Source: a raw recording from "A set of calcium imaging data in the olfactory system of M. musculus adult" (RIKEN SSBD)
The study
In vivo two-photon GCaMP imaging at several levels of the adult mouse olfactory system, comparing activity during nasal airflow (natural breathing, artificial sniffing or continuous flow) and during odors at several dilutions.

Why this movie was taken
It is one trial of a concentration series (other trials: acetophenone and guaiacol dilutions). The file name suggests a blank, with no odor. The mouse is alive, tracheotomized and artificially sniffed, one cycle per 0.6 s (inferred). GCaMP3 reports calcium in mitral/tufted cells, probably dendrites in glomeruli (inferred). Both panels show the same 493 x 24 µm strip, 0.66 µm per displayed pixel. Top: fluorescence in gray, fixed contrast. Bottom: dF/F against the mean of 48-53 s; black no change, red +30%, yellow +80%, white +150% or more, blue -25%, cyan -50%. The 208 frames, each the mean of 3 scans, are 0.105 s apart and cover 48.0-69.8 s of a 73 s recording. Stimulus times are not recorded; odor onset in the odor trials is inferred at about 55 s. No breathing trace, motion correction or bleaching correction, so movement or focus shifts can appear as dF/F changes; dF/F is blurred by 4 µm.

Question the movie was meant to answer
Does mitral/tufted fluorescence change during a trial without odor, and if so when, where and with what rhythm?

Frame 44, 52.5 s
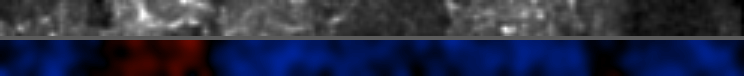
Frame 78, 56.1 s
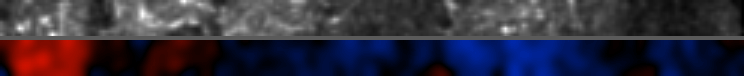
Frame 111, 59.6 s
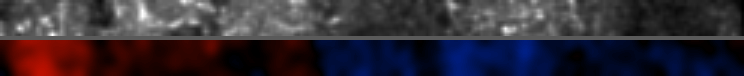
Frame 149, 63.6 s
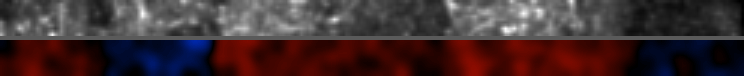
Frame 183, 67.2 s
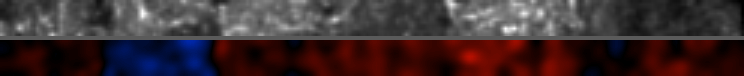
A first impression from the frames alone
One glomerulus gives a strong, on/off, eleven-pulse response in an apparent no-odor trial. The kymograph shows weak cycling until about 55.6 s, then eleven bright pulses, one per 0.6 s, the last at about 61.8 s. The first pulse is at full size, with no build-up. The last is still about 25-30% by the notes, and the next cycle reaches only about 3%. The border is sharp at 56.0-56.6 s and the fine structure stays put, so this is real mitral/tufted excitation. Clearance of a weak residual odor would often fade over several sniffs, so a step-like end points to a valve-timed stimulus: odor leak, mislabelled vial, solvent or tubing odor, or changed airflow sensed by one receptor class. A very sensitive glomerulus detecting contamination is the most ordinary explanation. The cause is inference.

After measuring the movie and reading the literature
One glomerulus answers a supposedly odor-free trial
In one trial that should have had no odor, one odor-input unit of a mouse's olfactory bulb brightened with each of 11 artificial sniffs, close to the time when odor was given in other trials; a trace of odor is the likeliest cause but was not measured.

One trial thought to be odor-free shows a clear neural response in one glomerulus of six measured. The cause could not be tested: there is no odor, flow or valve record, no second blank and no weaker dilution.

What is seen. A glomerulus gathers input from one receptor type. The near-end one (G1) jumps from sniff peaks of 0.06-0.27 to 0.94, gives 11 sniff-locked pulses that settle near 0.5, then drops to 0.05 on the twelfth sniff. The edge is sharp and the tissue stays still. The observation holds, except that the last pulse is about 45%. Display averaging or blur cannot make a step in one glomerulus; a focus step is very unlikely but was not measured.

The event lasts from 55.69 to 62.01 s. Odor responses in 4 of 4 other movies start at 54.95-55.37 s and the odor period ends near 62 s. The blank is therefore about a sniff late, even against acetophenone 1:2700 with nearly the same sniff phase. A delivery event is still by far the likeliest trigger.

Why G1? In 3 of 3 acetophenone movies this glomerulus is briefly excited, then falls 65-70% below baseline and loses its rhythm, while G5 holds a plateau at the two weaker strengths. That would suit a very sensitive, overdriven glomerulus; inhibition is possible too. Its onset peaks are smaller than its neighbors', so sensitivity is inferred. In the blank G1 is also unusually dim: 0.69 of G2, against 1.41-1.51 before acetophenone and 0.97 before guaiacol. Other glomeruli keep their ratios, detector offset does not explain it, and two matched fields argue against focus. Earlier acetophenone probably left it depressed.

The best account is trace acetophenone from the delivery system, too weak to block G1 or recruit others: about 55%. A blank-channel odor is next. Another rival deserves notice: G1's peaks in the blank only reach 1.05 of G2, below its usual 1.74-1.86, so cleaner air might have relieved a glomerulus held down by background odor. A mislabelled weak odor and an airflow change remain. Guaiacol 1:2700 gives no sustained G1 response (1 of 1), against both general carry-over and flow, though inhibition may hide either.

The likely source paper could not be read. The nearest opened work shows that sensitive mitral/tufted glomeruli often respond less as concentration rises; others show that traces drive few glomeruli and some follow delivery airflow. What remains new is one unexplained trial in one mouse. I classify it as a real response to a probable stimulus artefact; this trial should not serve as a clean zero for G1.

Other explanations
Solvent, plastic or tubing odor of the blank channel: about 14%. For: valve-like timing, one glomerulus. Against: does not explain why the responder is the one acetophenone collapses.
Relief: background air carries trace odor that holds G1 down, and the blank channel is cleaner: about 10%. For: low resting level, and response peaks below G1's usual peaks. Against: full-size first pulse, where gradual recovery is expected, and immediate fall afterwards.
Mislabelled, deliberately weak odor (the blank label is inferred from the file name): about 8%. Acetophenone at 1:2700 or stronger is excluded, as G3 and G5 would reach 1.6-2.6; guaiacol 1:2700 likewise, as G6 averages 1.13 there and 0.01 here.
Airflow change sensed by this glomerulus: about 8%. For: pulses at window end in G6 (blank 0.70, guaiacol 2.32) and G1 (guaiacol 0.42) suggest a valve-closing transient. Against: G2 is flat and G3-G5 change little; no sustained G1 response in guaiacol, though inhibition could mask it.
History-dependent unmasking by a clean-air valve event: about 3%.
Spontaneous burst 1%; focus or motion artefact 1%.

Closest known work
Nearest: PMC11908152 (opened, passages): nearly half of mouse mitral/tufted glomeruli rise then fall with concentration, and sensitivity correlates with that. Same: sensitive glomerulus best driven by little odor. Differs: controlled doses, awake mice, no blank response discussed in the passages read. Left over here: only a single unexplained blank trial and a long-lasting G1 collapse.
PMC6768483 (opened, passages): only the highest-affinity receptors respond at low concentration; a ventral lateral-bulb glomerulus follows external air and vacuum flow. Same: delivery-timed change without odor. Differs: sensory axons, lateral bulb, flow varied on purpose.
PMC9352350 (opened, passages): very low doses drive one or a few glomeruli, acetophenone listed at 1E-11; eductors washed against inter-trial contamination. Makes trace detection plausible; not this case.
PMC5719977 (opened, passages): separate tubing against cross-contamination, blank channel; adaptation to background odor.
PMC13116878 (opened, passages): cites Iwata 2017 for airflow responses in about 50% of sensory and 80% of mitral glomeruli.
PMC5890244 (opened, passages): M72 and acetophenone-like ligands; G1's receptor is unknown.
PMC6397952 (opened, passages): flows equalised to limit valve transients.

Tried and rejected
Motion: too small and similar in G1 and the rest. Saturation, repeated frames: none. Different tissue: field shifts at most 0.3 source pixel and the G1 footprint matches. G1 image correlation with the blank is 0.94 for acetophenone 1:900 and 1:2700, but 0.77-0.82 for the two movies shifted 0.3 pixel. Detector offset as cause of the dim G1: rejected. Guaiacol carry-over: G6 window mean 0.01. The G3 rise (z 2.3) was not used as evidence. Exact onset match with odor trials: came out against, the blank is later than 4 of 4. One script failed and was rerun. Searches gave no direct match.

